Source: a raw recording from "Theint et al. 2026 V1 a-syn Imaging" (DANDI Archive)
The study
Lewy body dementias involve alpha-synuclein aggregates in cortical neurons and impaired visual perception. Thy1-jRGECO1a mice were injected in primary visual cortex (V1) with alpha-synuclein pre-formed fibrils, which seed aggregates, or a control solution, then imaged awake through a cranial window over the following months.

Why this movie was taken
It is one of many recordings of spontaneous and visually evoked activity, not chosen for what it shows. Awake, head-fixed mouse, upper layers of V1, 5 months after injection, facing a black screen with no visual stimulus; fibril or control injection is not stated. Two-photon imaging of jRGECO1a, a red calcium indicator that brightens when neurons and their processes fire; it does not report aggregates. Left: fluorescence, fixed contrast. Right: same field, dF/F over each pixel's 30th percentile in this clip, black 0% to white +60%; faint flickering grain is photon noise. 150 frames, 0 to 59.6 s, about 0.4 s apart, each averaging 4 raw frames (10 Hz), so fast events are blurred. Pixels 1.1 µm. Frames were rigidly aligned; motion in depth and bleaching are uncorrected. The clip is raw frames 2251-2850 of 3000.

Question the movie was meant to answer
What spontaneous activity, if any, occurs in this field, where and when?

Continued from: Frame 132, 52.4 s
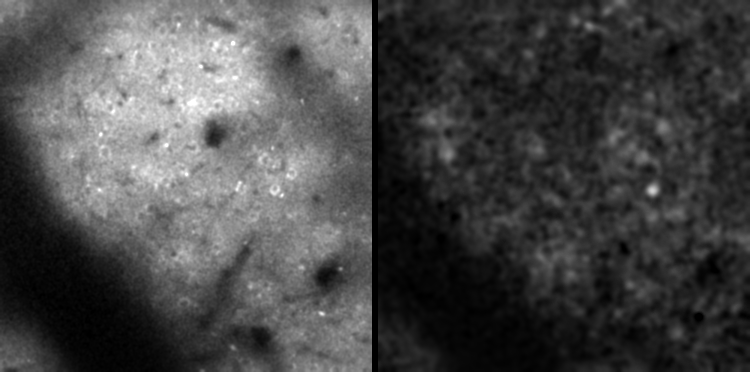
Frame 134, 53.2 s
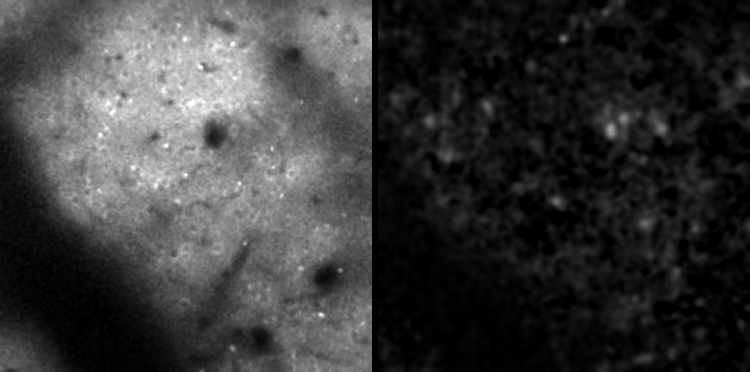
The field settles over two samples, from about 10% above its usual level to 6% at 52.8 s and 4% at 53.2 s, leaving several neurons raised above it. The ring-like cell right of centre drops from about 30% to under 10% above its surroundings by 52.8 s and to almost nothing by 53.2 s. That speed suits jRGECO1a, which in Thy1 mice halves its signal in 0.1 to 0.2 s after firing (PMC6181368). The ring dims as the indicator releases calcium, and the punctum touching it stays as bright as before, so a brief burst remains the better explanation.

Other neurons follow out of step. A site farther up, right of centre, peaks at 52.8 s and is weaker at 53.2 s. One on the left peaks at 52.8 s, at about 25%, then weakens, as calcium clearance after brief spiking would predict. To the right of the central penetrating vessel, a diffuse patch at 52.8 s resolves into two compact sites at 53.2 s, one of them over 30% up, possibly neighbouring neurons or dendrites.

The thin branching vessel below and left of centre has returned by 53.2 s, so the depth is probably still changing. An elongated site beside that vessel is more likely a focus effect.

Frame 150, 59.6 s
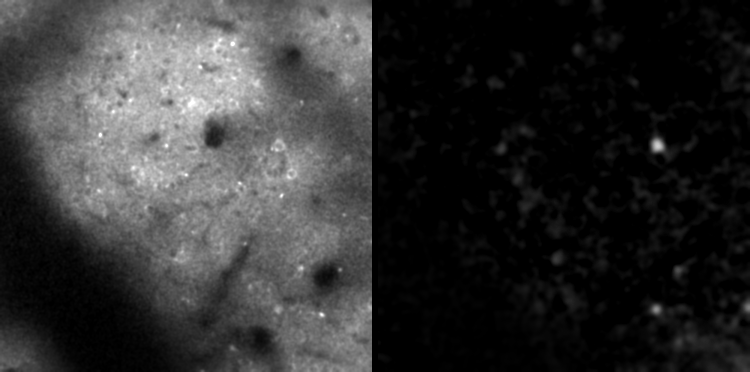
The network ends the clip with low neuropil and one neuron right of centre firing again and again. It is the pyramid-shaped cell that fired at 38.0 and 49.2 s, not the cell that jumped at 52.4 s, which lies lower and stays dark. It leaps to about 45% above its surroundings at 54.0 s, falls through 54.4 and 54.8 s and fades by 56.4 s. It rises again to about 30% at 57.2 and 57.6 s, eases without reaching baseline, and climbs to about 40% at 59.6 s, while most neuropil is low. A ring just below it stays sharp and steady, and a punctum beside it remains visible whether the cell is bright or dark, so the plane has not left it. Repeated bursts, each loading calcium that is then cleared, fit well.

Other cells join briefly. A ring-like cell just right of centre, active at 22.0 s, peaks at 55.6 s at about 25%. A cell below centre is raised at 56.0 s and again at 57.6 s, fading afterwards, and the far-right border cell is raised at 57.2 s. Small neuropil rises at 55.2 and 57.2 s do not last. Two compact lower-right sites at 59.6 s cannot be followed further. The signals stay sparse and staggered, without a convincing network-wide burst.

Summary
Excitatory neurons in upper V1 take up calcium when they spike. jRGECO1a brightens as it binds that calcium and in Thy1 mice loses half its signal within 0.1 to 0.2 s (PMC6181368), so signals lasting seconds need repeated firing. With a black screen, firing should reflect ongoing cortical activity and internal state. Compact signals appear out of step in scattered cells through the minute. One pyramid-shaped cell right of centre fires repeatedly, near 0.4, 38.0, 41.6, 49.2, 54.0, 57.4 and 59.6 s, reaching 45% above its surroundings. Single strong transients come from a lower-right cell at 5.6 s (about 50%), a cell below centre at 22.4 s and one right of centre at 52.4 s; a cell at the far-right border fires around 32.0 and 36.8 s. The whole field also rises and falls together by several per cent, most between 51.2 and 53.2 s. Tissue clearly moved in depth during that episode. In most other swings the fine anatomy hardly changed, so weak shared neuropil activity is at least as likely.

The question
Yes, spontaneous activity occurs: sparse, local and staggered cell signals, most on the right and in the lower right, with busier spells around 36 to 39 s and after 51 s. The best evidence is the repeating cell, because a ring below it stays sharp and steady whether the cell is bright or dark. Across the field, compact brightenings above 20% are common and dimmings of that size are absent; movement through focus alone should give both. Slow, weak signals, such as those on the lower left from 26.8 to 32.8 s, could include drift in focus. Field-wide swings are shared but small, and I cannot assign them between neuropil activity and movement. The movie cannot show a fibril effect.

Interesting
1. One cell right of centre fires at least six times, four of them after 49 s, while its neighbours stay mostly dark. It could be an unusually excitable neuron or one following the animal's state. Confidence that it is real firing is high; the cause is unknown. The full recording, with running and pupil traces, would test it.

2. Field-wide fluorescence changes by up to 9% in 0.4 s while fine anatomy stays the same, and the bright puncta do not scale with it, so laser power is not the cause. It could be shared neuropil calcium, as cortical state fluctuates, or slight movement. Axial shifts of several microns occur in running mice but change large structures little (PMC7318612). Confidence is moderate. A calcium-independent second channel would separate them.

3. The brightest puncta persist throughout, most with little dF/F. They could be indicator held in lysosomes, where jRGECO1a collects (PMC4846379; seen in Thy1 lines too, PMC6181368), or autofluorescent lipofuscin. I am sure that they persist, but unsure what they are. Lysosome staining, spectral imaging and unlabelled littermates would help identify them.

